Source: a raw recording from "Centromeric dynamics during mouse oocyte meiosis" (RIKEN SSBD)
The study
The collection covers SUMO, PIAS ligases (SUMO ligases), Sgo2 and PP2A at centromeres, and centromeric cohesion, in living mouse oocytes. Sgo2 (shugoshin 2) is generally known as a protector of centromeric cohesion.

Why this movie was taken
It is one of several recordings of Sgo2-/- oocytes expressing mNeonGreen-PIAS1-CENP-C, in which CENP-C targets the fused PIAS1 to kinetochores. The collection also has Sgo2+/+ oocytes with mNeonGreen-CENP-C lacking PIAS1. Left panel: confocal fluorescence, a maximum projection of 21 planes 1.2 µm apart, so depth is lost and objects can overlap. Green is the fusion; magenta is unnamed for this set, probably H2B-mCherry (chromosomes). Right panel: transmitted light, middle plane only. Field 30 µm. 398 frames about 1.81 min apart, 0 to 717.2 min from the first frame, whose meiotic stage is not recorded. No treatment time is given. Contrast is fixed per channel, bleaching is uncorrected, and 8 frames are missing (black). Whole-field jumps are probably microscope re-centring. The recording was not chosen for what it shows and may be uneventful.

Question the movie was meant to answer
Not stated; probably, how do chromosomes and their kinetochore signals behave over time in an Sgo2-/- oocyte with PIAS1 targeted to kinetochores?

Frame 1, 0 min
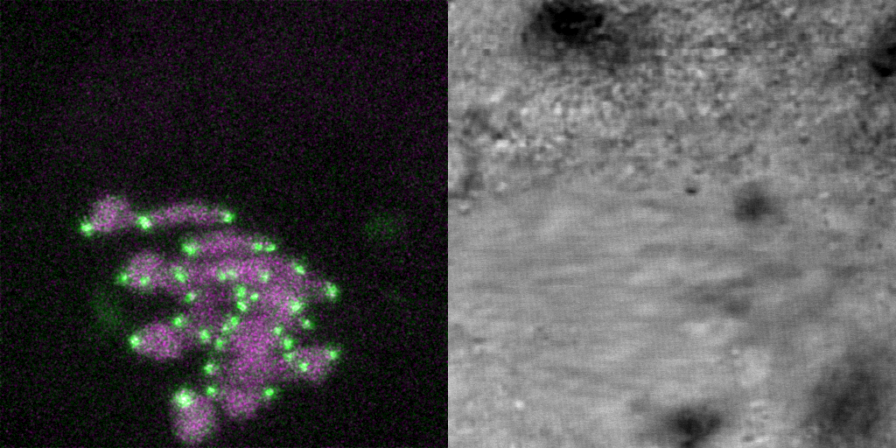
This is the meiotic spindle region of a mouse oocyte, where chromosomes must be separated without losing the wrong cohesion. In meiosis I, each bivalent is a homologous pair joined by chiasmata and by cohesin along the arms. Mouse centromeres lie near chromosome ends, so a bivalent under tension has kinetochores at its two extremities. Separase normally cuts arm cohesin at anaphase I, while Sgo2 with PP2A shields centromeric cohesin so sister chromatids stay paired until meiosis II. This oocyte lacks Sgo2, and CENP-C brings the SUMO ligase PIAS1 to its kinetochores; the movie can show how chromosomes and kinetochores then behave, though without its controls it cannot isolate either effect.

The oocyte is probably in prometaphase or metaphase I. PIAS1-CENP-C is concentrated in discrete foci, and several elongated chromosomes carry foci at both ends, as expected of bivalents pulled toward opposite poles. Their long axes roughly follow the streaks in the granule-poor zone in transmitted light, probably the spindle. Congression looks incomplete, with some chromosomes lying outside the central mass. One chromosome end shows two close foci, perhaps resolved sister kinetochores, although projection could place unrelated ones side by side. Faint fusion-protein haze on either side may mark the spindle poles.

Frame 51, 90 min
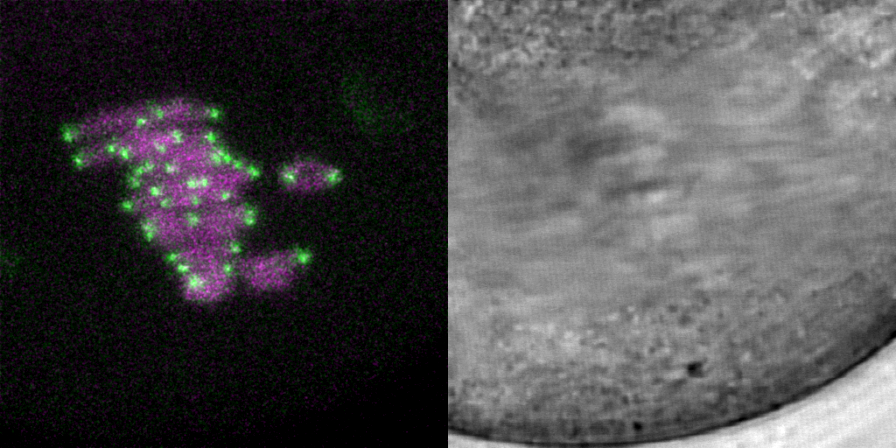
The oocyte is still in prometaphase-like meiosis I at 90 min: most bivalents gather into a better-ordered plate, while one chromosome shuttles between the two spindle poles. Kinetochores in the central mass increasingly line its two sides, most clearly around 76–81 min, as expected of bi-oriented bivalents under opposing pulls. The fusion-protein haze stays on either side of the chromosomes, supporting the spindle-pole reading.

The wandering chromosome can be followed almost throughout. It lies on one pole's side until about 11 min, rounds the plate edge at 13–14 min and sits toward the other pole, up to about 14 µm from the plate's middle, until 36 min. It is hidden against the plate at 40–42 min, emerges toward the first pole, stays there to 69 min, then rounds the edge again to the second pole's side by 76 min. Its two foci stay within about 3 µm of each other, usually turned toward the nearer haze. This suggests a bivalent with both kinetochores on one pole that repeatedly lets go and is captured by the other.

At 90 min it touches the plate edge, while two other chromosomes bulge from the plate; one has foci at opposite ends, so it is probably bi-oriented but off-centre. PIAS1 could be disturbing attachment, but that needs the controls. No separation toward the poles is visible. The cell edge has entered the field, so the spindle may be nearing the cortex.

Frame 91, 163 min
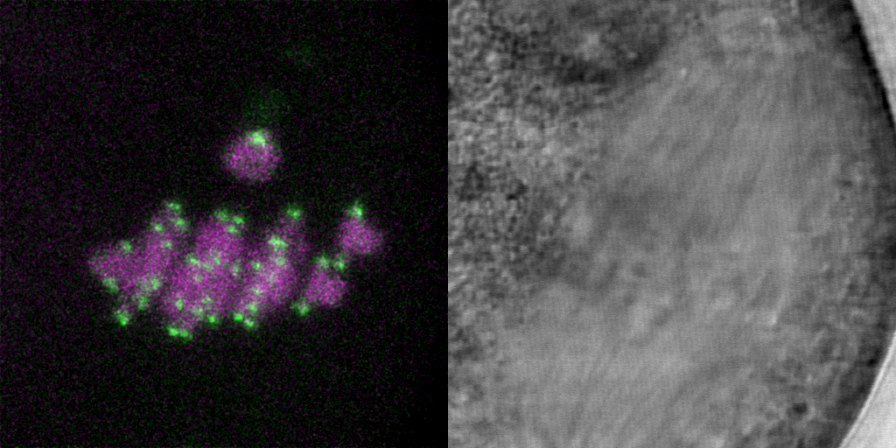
The oocyte is still in prometaphase-like meiosis I: most bivalents are held between the poles, but the same shuttling chromosome keeps failing to align. The two chromosomes bulging from the plate at 90 min have rejoined it by 103 min. The shuttling one leaves the plate edge at 92 min, lies toward the opposite pole as far as 18 µm from the plate's middle at 105 min, and rounds the plate edge nearest the cortex at 117–123 min. From 126 to 163 min it stays on the other pole's side, its close foci mostly turned toward that pole's haze. That suggests a mono-oriented bivalent, with no opposing pull to centre it; an unpaired homologue with resolved sister kinetochores would look similar. Repeated pole changes without alignment suggest that its attachments are released but replaced by equally one-sided ones.

The plate loosens around 139–150 min, then by 163 min its bivalents form columns along the spindle axis, kinetochores toward both poles. Nothing indicates anaphase; persistent misattachment could be keeping the spindle checkpoint active. The spindle axis and nearest cortex turn together, so the whole oocyte probably rotated, leaving the spindle roughly parallel to the cortex.

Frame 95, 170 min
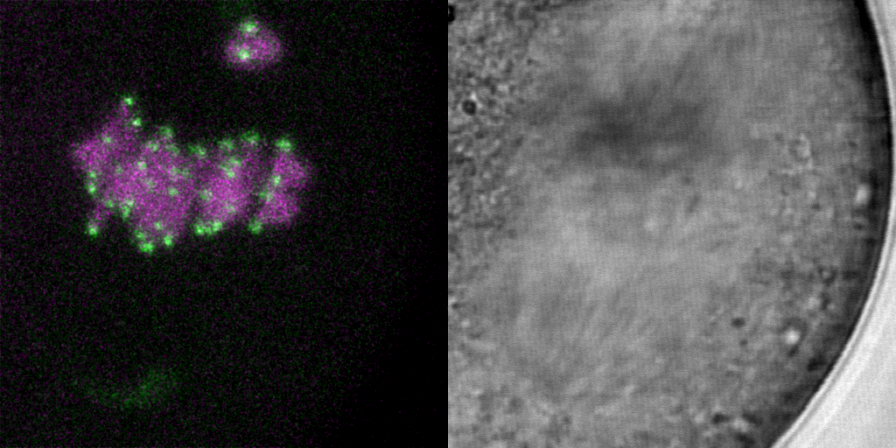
The off-plate chromosome's two kinetochores part briefly, without any lasting change in attachment being shown. Through 168 min its foci stay clustered toward the nearby pole, but at 170 min they lie roughly 2 µm apart along the spindle direction, one facing that pole and the other facing the plate. If this is a mono-oriented bivalent, one homologue's kinetochore may have loosened its grip on the near pole. However, the same foci parted by nearly 3 µm at 81 and 119 min and did not lead to alignment, so this is within the chromosome's usual movement. It has not moved toward the plate; rotation within the projection, or widely parted sister kinetochores, could also separate the foci.

At the plate edge nearest the cortex, two small, apparently bi-oriented chromosomes draw closer together by 168 min, suggesting local tightening of alignment, though tilt may contribute. The other bivalents keep kinetochores toward both poles, with no sign of anaphase.

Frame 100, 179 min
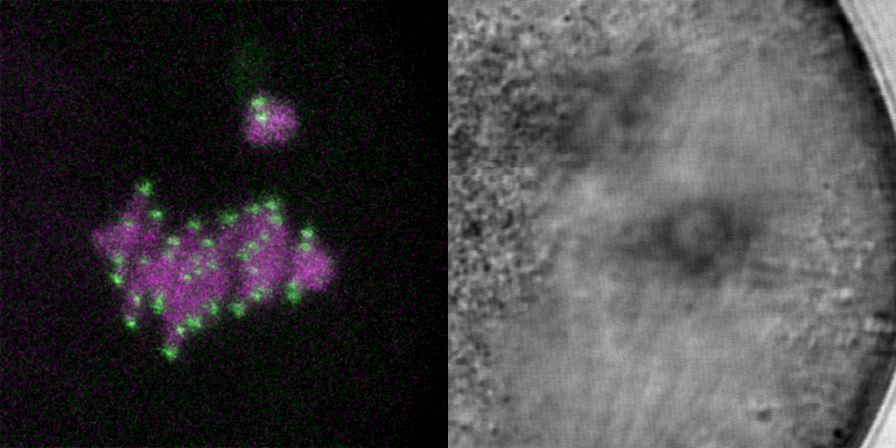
The off-plate chromosome's kinetochores close up again, so its mono-oriented state persists. They were about 2 µm apart along the spindle direction at 170 min, lie less than 1 µm apart by 172 min, and at 177–179 min both sit at the edge facing the near pole's haze, about 1.2 µm apart. The chromosome stays about 9–10 µm from the middle of the plate, so there was probably no lasting grip from the far pole. A brief capture that failed, or tumbling seen in projection, would both fit.

Alignment continues at the plate edge nearest the cortex. The two small chromosomes, stacked along the spindle axis at 170 min, now overlap as one compact mass, with paired foci facing each pole. This fits two bi-oriented bivalents levelling side by side. Elsewhere single kinetochores jut briefly toward a pole, which suggests shifting tension, and homologues have not separated.

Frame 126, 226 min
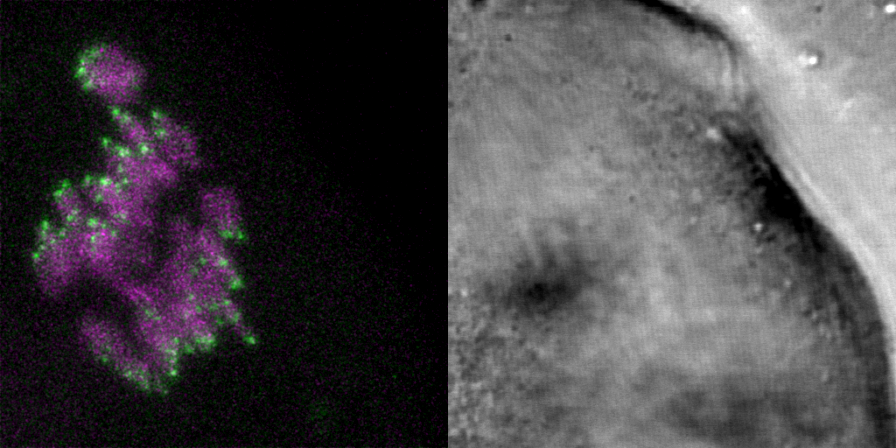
The oocyte has entered anaphase I. Up to 222 min its bivalents span one plate with outer kinetochore rows about 8 µm apart; by 224 min the rows are about 11 µm apart, and by 226 min the chromosomes form two groups, PIAS1-CENP-C foci leading on opposite outer faces, about 12 µm apart. Separase has probably cut arm cohesin, letting spindle pulling part the homologues, though chromatin still links the groups. Foci become dimmer and rise from about 50 to over 70, so sister kinetochores probably resolve from each other. That alone does not show Sgo2 loss: in an Sgo2+/+ oocyte with CENP-C alone, foci multiply at anaphase I too. In other Sgo2-deficient oocytes centromeric Rec8 cohesin disappears at anaphase I onset (PMC8629431), but projection cannot show whether sisters part here. The polar haze also fades.

The off-plate chromosome never aligned. Its two foci, still turned toward one pole at 222 min, become four or five smaller foci by 226 min, as expected of an intact bivalent with four sister kinetochores. It lies beside that pole's group, so both homologues may go to one pole. Misattachment did not block anaphase, so any checkpoint signal was not enough; mouse meiosis I is known to tolerate rare misaligned bivalents (PMC3898714).

The cortex beside the spindle changes from convex to flattened or slightly indented, probably through actomyosin contraction beginning cytokinesis.

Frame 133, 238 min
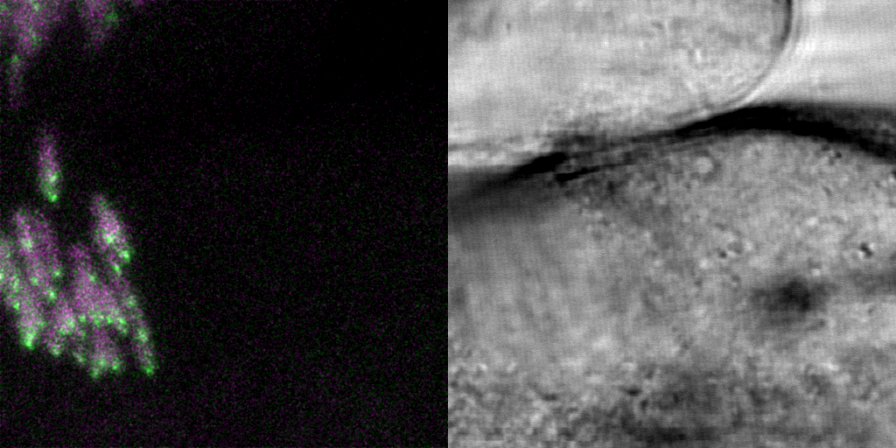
The oocyte completes most of its homologue separation while cytokinesis closes between the two chromosome groups. Chromosomes approaching one pole are now rod-like, PIAS1-CENP-C foci leading and arms trailing, as expected when kinetochore pulling drags near-terminal centromeres. One chromosome lags behind this group. At 229–231 min a thin strand still joins it to a small chromosome whose focus faces the other pole, so they are probably homologues parting late; by 233–235 min a gap separates them, and their last link, perhaps late-resolved arm cohesin or entangled DNA, probably gave way. The lagging chromosome's kinetochore end still faces the nearer pole and it stays several micrometres behind.

PIAS1-CENP-C signal on the arms between foci also rises from 231 min. CENP-C without PIAS1 does the same after anaphase in an Sgo2+/+ oocyte, so this is probably a property of CENP-C or of compacting chromatin.

The flattening at 226 min is now supported as an early furrow. The cortex folds in, a boundary reaches inward by 231 min, and by 237–238 min a rounded, granule-poor cell, probably the polar body, abuts its sister; abscission is not shown. The whole division axis turns with the cortex.

The other group, which the misaligned chromosome had joined by 226–228 min, moves to the rounded cell's side and largely leaves the field. The misaligned homologues may therefore have gone to the polar body together, but their final place and sister-centromere cohesion remain unresolved.

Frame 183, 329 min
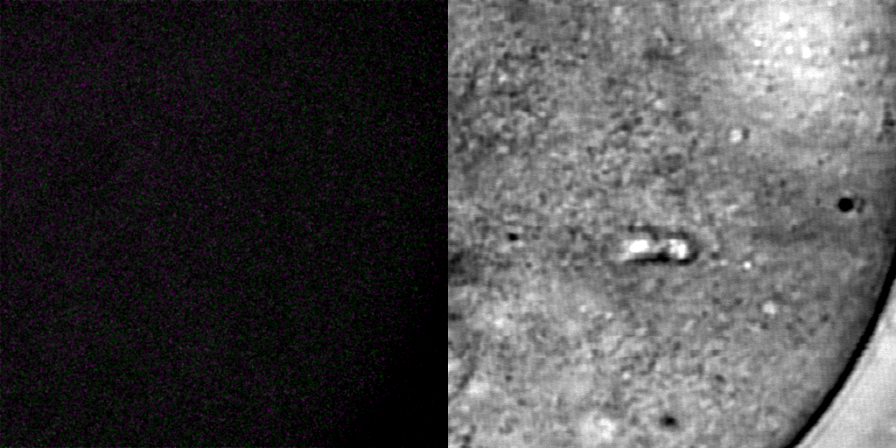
The oocyte's chromosomes can no longer be followed: between 240 and 244 min they slide out past the edge of the field, and through 329 min only cytoplasm and a stretch of cortex remain. No PIAS1-CENP-C foci or chromatin appear in any projection. This is tracking loss as the field or cell shifted, not kinetochore disassembly or bleaching, because chromatin and foci are still bright as they cross the edge. Whether sister chromatids stay joined without Sgo2, and whether a meiosis II spindle forms, therefore cannot be judged.

The cell, probably the same oocyte, looks intact. Its visible cortex is smooth and convex from about 267 min, with no furrow here, and faint diffuse fluorescence stops at the cell edge by 329 min, perhaps soluble reporter or autofluorescence. The cytoplasm is granular inside and smoother near the cortex at 269–298 min. Small organelle or vesicle clusters change position, but streaming cannot be distinguished from cell rotation or stage movement.

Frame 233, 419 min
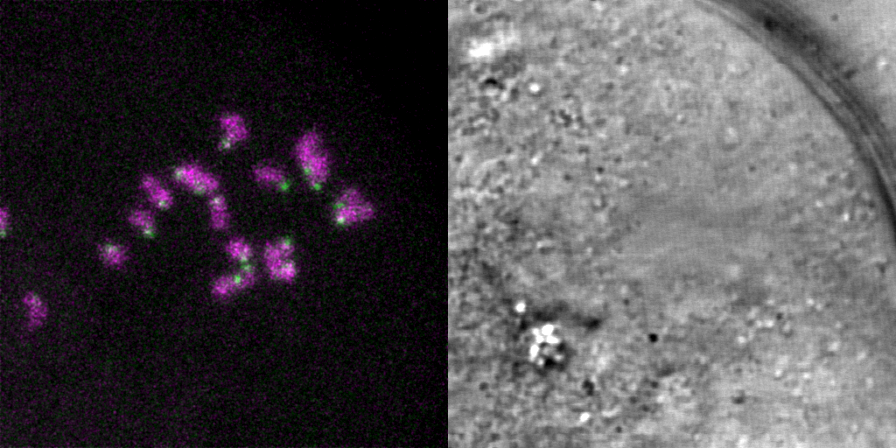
The oocyte is now probably in a meiosis II-like state in which its chromosomes have not formed a plate. Chromatin and PIAS1-CENP-C foci slide back in across the field edge from 361 min and fill the field by about 374 min, close to a smooth cortex, which supports tracking loss rather than kinetochore disassembly, assuming the same oocyte. An organelle-poor zone nearby probably marks a spindle.

Many chromosomes are short rods with a focus at one end, dispersed over more than 15 µm with stragglers farther out. They keep rearranging without aligning through 419 min. Many kinetochores face inward with arms outward, most clearly in a rosette at 405 min, as if pulled toward a shared pole.

Single chromatids would behave this way: without a sister, a kinetochore has no opposing partner to build tension. In other Sgo2 knock-out oocytes, sisters fall apart in anaphase I and cannot form tension-bearing attachments in metaphase II (PMC5612927). The pattern here favours the same, though the loss itself was not filmed. V-shaped bodies with two foci could be surviving sister pairs or chromatids overlapping in projection, and PIAS1's contribution remains unknown.

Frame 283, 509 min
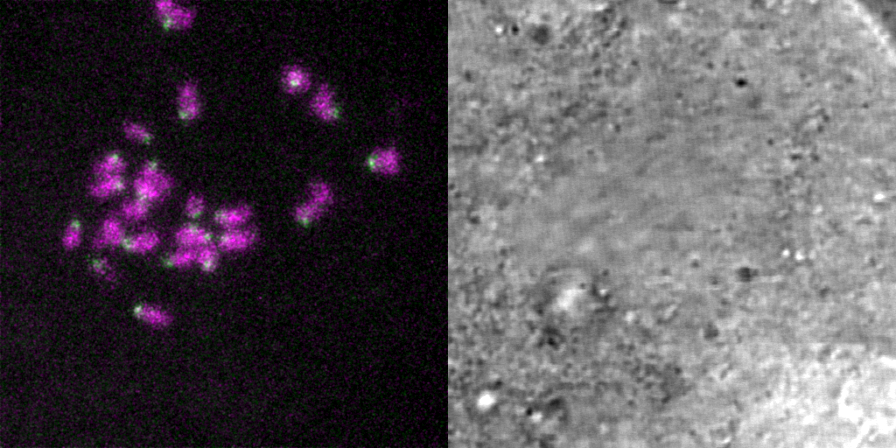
The oocyte remains in a meiosis II-like state, its chromosomes condensed but not yet aligned. They split loosely into two groups at 434 min and spread over most of the field by 450–464 min. By 491–509 min many crowd together at one side of the organelle-poor zone, probably the spindle, while others stay around its margin, some more than 10 µm away. This is uneven gathering rather than alignment, and no coordinated anaphase is visible.

Most isolated bodies carry PIAS1-CENP-C at one end. Several outliers turn it inward, as if microtubules hold them from one side, but foci in the cluster point in mixed directions, so the earlier shared-pole reading cannot apply to all. Isolated bodies cover about 5 µm², against about 12 µm² for the off-plate bivalent of meiosis I. I count roughly 23–25 bodies at 509 min, more than the 20 sister pairs normally retained. That modestly supports at least some separated sisters, although missegregation could add chromosomes and overlap makes the count uncertain. Without sister cohesion, attachments would gain no opposing tension, which probably explains the continual rearrangement.

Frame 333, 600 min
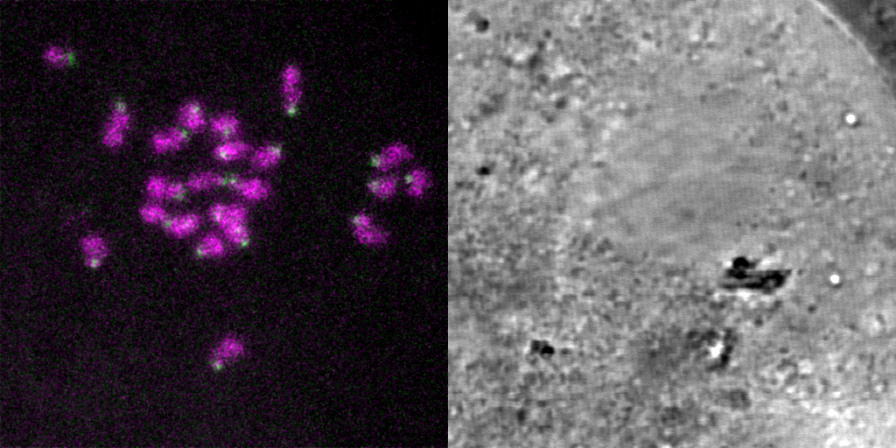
The oocyte's chromosomes now begin to gather in the middle of the organelle-poor spindle zone, forming a partial, ragged plate that persists but does not take in all of them. After lying in irregular clusters through 540 min, many make a central group at about 546–555 min. By 569 min that group is most ordered, with its rods lying side by side, roughly along the faint streaks. It opens slightly by 600 min but does not disperse: about half of the visible chromatin lay within a circle 12 µm across at 546 min, and nearly two thirds does at 573–600 min.

The remaining chromosomes lie on both sides, some about 12 µm from the group's middle, suggesting a bipolar spindle with chromosomes near both poles. The cluster at one side has PIAS1-CENP-C foci facing inward and arms outward, as if held by that pole.

Single chromatids can probably visit the middle if one kinetochore binds both poles, or if spindle forces push on their arms. Some central rods meet focus to focus, so surviving sister pairs remain possible. I count about 25 bodies at 600 min and up to nearly 30 when they are more spread, at 528–566 min, with some cut by the field edge; nothing resembles coordinated anaphase.

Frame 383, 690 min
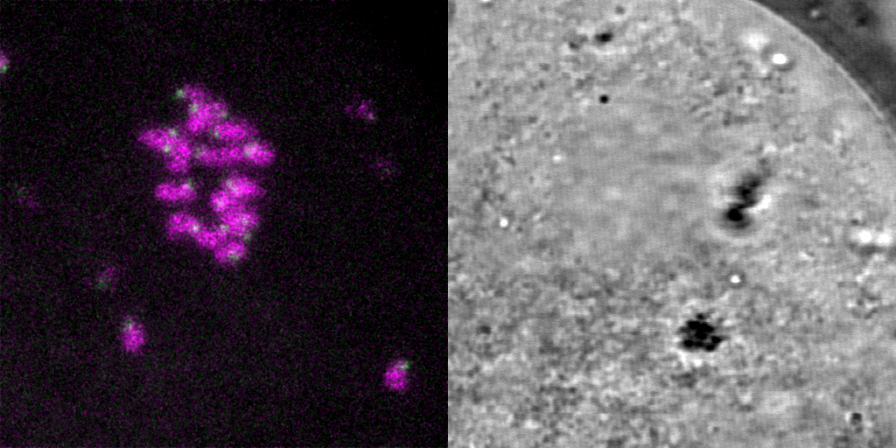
The oocyte's chromosomes continue to gather into the most compact plate-like arrangement of this meiosis II-like stage so far, though it remains incomplete. At 614–630 min the central chromosomes encircle a clear core, probably a belt around the spindle's microtubule bundle seen partly end-on. The belt breaks up in projection by 645 min. Rods then line up side by side at 659 min and hold a narrower band, about 12 µm long, from 676 to 690 min. Spindle tilt could account for part of the change from ring to band, but the central group itself is never lost: it holds about 65–70% of the visible chromatin at 609–672 min and about 80% at 690 min. Alignment is therefore slow and partial rather than absent.

Several rods on one side carry PIAS1-CENP-C at the end facing the band's middle, arms poleward. Single kinetochores bound to both poles could do this, but surviving sister pairs lying end to end would look similar.

Chromosomes remain off the band on both sides. Some are faint at 690 min, probably near the edge of the imaged depth, so fewer bright outliers need not mean they congressed, and this inflates the last figure. Nothing indicates anaphase II.

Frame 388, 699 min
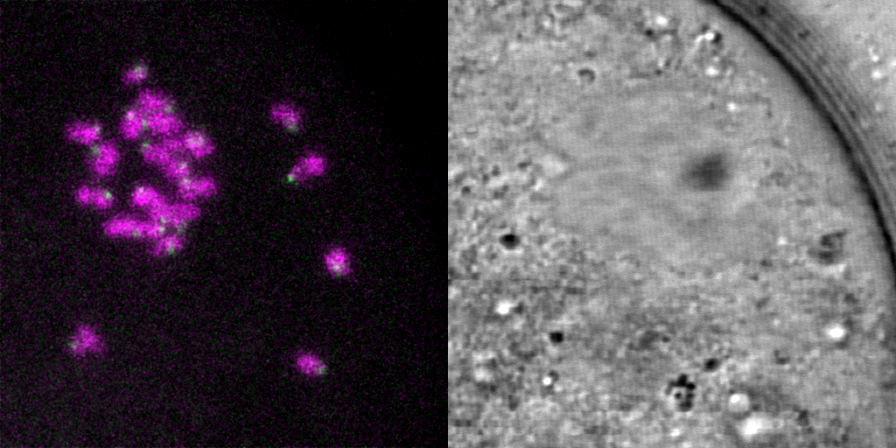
The oocyte holds its partial meiosis II-like plate, but alignment goes no further. The belt now looks like two loose columns around a clear gap. Several rods in the column away from the cortex keep PIAS1-CENP-C at the end facing the gap. That argues against anaphase II, in which kinetochores would lead toward the poles. At one end of the belt a small chromosome becomes separate from 694 to 697 min, then lies closer at 699 min, so its hold may be weak, though spindle tilt could contribute.

The faint chromosomes on the cortical side brighten by 694 min while the transmitted-light focus also shifts, which confirms that they had been near the depth limit rather than congressed. One pivots between 696 and 697 min: its single focus turns from pointing along the cortex to facing the spindle. Probably microtubules caught its kinetochore, or it tumbled, but it has not reached the plate. One focus per outlying rod fits separated chromatids lacking opposing tension; overlapping sister foci remain possible.

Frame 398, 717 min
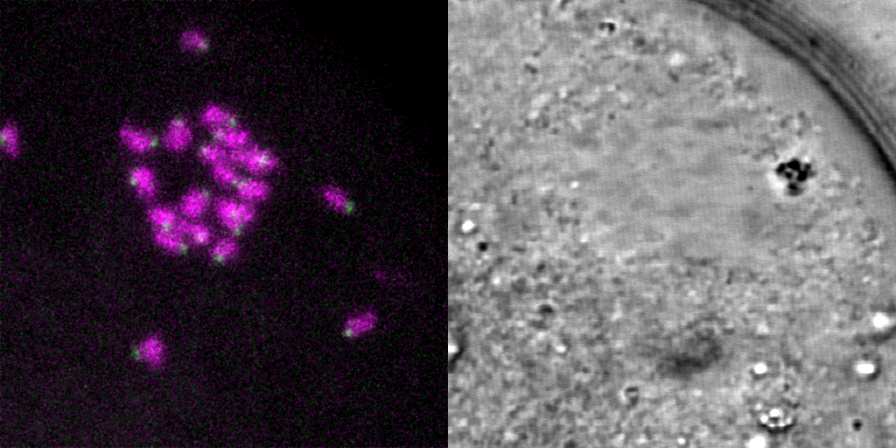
The oocyte keeps a meiosis II-like arrangement to the end of the recording, with most chromosomes held as a ring and no anaphase II. From 708 min the loose columns open into a ring about 10 µm across around a chromosome-poor core, probably because the spindle tilts and is seen more nearly end-on. The columns at 699 min were therefore probably two sides of this ring, so kinetochores facing the gap were weak evidence about poleward direction; the single, undivided group is better evidence against anaphase.

The weakly held chromosome leaves the ring: it is still about 2 µm away at 705 min, then roughly 5 µm at 712–717 min, probably for lack of balanced pulling, though tilt may exaggerate this. Other chromosomes remain scattered, most with one PIAS1-CENP-C focus; those on the cortical side fade and return with imaging depth. Mouse eggs normally arrest in metaphase II, so waiting is expected, but persistent outliers fit lost sister cohesion. Its cause, including PIAS1's role, remains unresolved.

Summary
In meiosis I, spindle pulling aligns homologue pairs, arm cohesion gives way at anaphase, and Sgo2 would normally keep sister centromeres joined. In this Sgo2-/- oocyte, most bivalents held a plate with PIAS1-CENP-C foci facing both poles (0–222 min). One chromosome, probably a single mono-oriented bivalent followed almost throughout, shuttled between the poles five times without aligning and stayed at one pole from about 126 min; its two kinetochores repeatedly parted by 2–3 µm and closed again. Anaphase I was under way by 224 min, when foci also multiplied and dimmed, and cytokinesis, probably releasing a polar body, followed by 238 min. Chromosomes then slid out of the field (240–244 min) and came back in from 361 min, probably in the same oocyte. They were now short rods, most with a focus at one end, around a zone probably occupied by a spindle. They scattered most at about 455 and 528 min, then slowly gathered: a central group formed from about 546 min and held roughly 80% of the visible chromatin, as a loose band or ring, by 690–717 min. Outliers persisted and no anaphase II was seen by 717 min.

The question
The movie answers this partly. It clearly shows the sequence of behaviours: bi-oriented bivalents with one persistent straggler (90, 163 and 170 min), homologue separation (224–238 min), and a dispersed second stage that aligns slowly and incompletely (374–717 min; see 600 and 690 min). PIAS1-CENP-C remains at kinetochores whenever chromosomes are in view. One focus per rod fits premature sister separation, as reported for Sgo2-deficient oocytes (PMC5612927), but the transition fell in the unseen interval (329 min), and overlapping sister foci cannot be excluded. A second Sgo2-/- oocyte with the same fusion also scattered its chromosomes after polar body formation, while an Sgo2+/+ oocyte with CENP-C alone formed a compact second-stage plate. These differ in both genotype and fusion, so PIAS1's contribution still needs Sgo2-/- oocytes lacking it and Sgo2+/+ oocytes carrying it. Polar haze, focus multiplication at anaphase I and the later signal on chromosome arms all occur without PIAS1.

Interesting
1. Anaphase I began with a chromosome still beside one pole, suggesting a weak or satisfied checkpoint. I am confident of the misalignment and the pole-to-pole shuttling, less of its attachment state. Its two foci became four or five at anaphase, which favours an intact bivalent over an unpaired homologue. Imaging Mad2 with cold-stable microtubules would test the checkpoint, and comparing genotypes would test PIAS1's role.

2. About 25 bodies are countable at 600 min and up to nearly 30 at 528–566 min. That is more than 20 sister pairs but fewer than the 40 expected if every sister separated and stayed in the egg. Some sisters may have entered the polar body, some bodies may be intact pairs, or overlap and chromosomes beyond the field may lower the count. Chromosome spreads of egg and polar body, with kinetochore counts, would decide.

3. PIAS1-CENP-C signal per focus falls by at least a quarter during meiosis I itself, drops further as foci multiply at anaphase, and in the second stage is about 40% below the start but only slightly below late meiosis I, while chromatin stays bright. Bleaching or gradual protein loss could explain the early decline, and smaller, resolved kinetochores the anaphase drop. The polar haze disappears at anaphase and does not return detectably. The dimming is clear, its cause uncertain; sparse imaging and photobleaching recovery, with a CENP-C-only control, would help.

